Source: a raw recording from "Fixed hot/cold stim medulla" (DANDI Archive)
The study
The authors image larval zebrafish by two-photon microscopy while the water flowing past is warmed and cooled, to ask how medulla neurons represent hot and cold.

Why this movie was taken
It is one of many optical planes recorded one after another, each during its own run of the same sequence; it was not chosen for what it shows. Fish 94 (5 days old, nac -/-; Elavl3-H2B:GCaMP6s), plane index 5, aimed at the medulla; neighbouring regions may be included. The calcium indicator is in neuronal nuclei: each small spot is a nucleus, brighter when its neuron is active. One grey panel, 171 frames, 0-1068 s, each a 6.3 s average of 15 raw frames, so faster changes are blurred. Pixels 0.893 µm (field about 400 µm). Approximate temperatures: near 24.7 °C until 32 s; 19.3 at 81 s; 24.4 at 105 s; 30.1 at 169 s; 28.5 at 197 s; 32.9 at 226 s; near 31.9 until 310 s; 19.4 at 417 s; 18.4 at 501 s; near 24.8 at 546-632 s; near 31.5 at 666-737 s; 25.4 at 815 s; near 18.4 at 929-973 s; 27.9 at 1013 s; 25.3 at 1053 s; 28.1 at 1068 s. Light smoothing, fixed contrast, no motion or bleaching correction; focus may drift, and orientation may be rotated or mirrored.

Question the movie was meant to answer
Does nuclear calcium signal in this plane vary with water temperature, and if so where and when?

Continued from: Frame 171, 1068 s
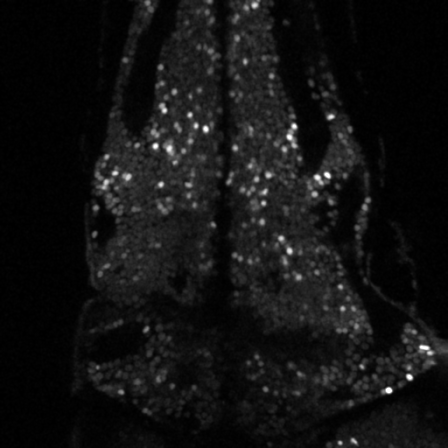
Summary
Medullary neurons probably receive skin temperature signals through trigeminal input, and firing raises nuclear calcium, which clears slowly. Most cooling-recruited neurons here follow falling temperature more than cold itself. Lateral neurons on both sides and large neurons at the broad end peaked as each fast cooling ended (75–82, about 415–421 and 930–936 s), then faded although the water stayed cold. During the cooling from heat, the row and large neurons at the broad end rose again, peaked at 804–817 s, fell back as cooling paused near 25–24 °C, and recovered when it resumed after 873 s. Adaptation may add to these declines. A compact broad-end pair behaves differently: it lit near 20–21 °C in all three cold exposures, stayed bright through both long plateaus and switched off on rewarming.

Heat recruited another set along the pockets' inner margins. These neurons lit near 27–29 °C (157–163 and 647–653 s), stayed bright through both hot plateaus and faded on cooling through about 27 °C. Midline columns flared at cold, baseline and hot temperatures, so they are probably motor-related or partly produced by movement. Focus shifts limit every comparison.

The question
The movie answers largely yes, with limits. Nuclear calcium signal varies with temperature, and the recurrences make chance unlikely. Warm-associated activity is clearest along the inner margins: bright at 163–345 s and 653–766 s, dim in baseline and cold. Cooling-associated activity is clearest laterally and at the broad end, at 75–82, 377–427, 800–817 and 917–936 s. Cold-level activity is clearest in the broad-end pair, at 75–94, 408–509 and 917–980 s, although its site also brightens in parts of the hot periods. A neighbouring plane of the same fish, in its own run, shows the same margin and row patterns. Many other cells follow no consistent temperature pattern. The tissue plane shifts with temperature and jumps around 653 s and after 1000 s, so the last warming, when the margin stayed dim to 1030 s, is a poor test. Registered single-cell traces are needed.

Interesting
1. Broad-end and lateral neurons fade when cooling stops or nearly stops, while a few cells hold through the cold. This looks like separate signals for falling temperature and for cold level. I am fairly confident of the timing, moderately of the cause. Cooling at several rates to the same temperature, with volumetric imaging and tracked nuclei, would test it.

2. A few cells at the chain-side edge of the small-cell region lit briefly in the first 10–35 s of all three rewarmings from cold (94–106, 528–534, 980–993 s). They could report warming onset, but cells at this site are also active in heat, and I am not sure they are the same cells. My confidence is low to moderate. Repeated small warming steps from different starting temperatures would test it.

3. Axial smearing, probably from swimming or struggling, was strong in none of the 43 frames below 22 °C and in about 40% of those above 26 °C. Midline columns also change sides in heat (214–220, 741–760 s) and recur at steady temperature (584–628 s). They may be turning circuits, which in other larvae switch sides more often in warm water [PMC10171858], but the jump at 1062–1068 s implicates plane shifts. Simultaneous tail recording and a calcium-insensitive nuclear marker would decide.

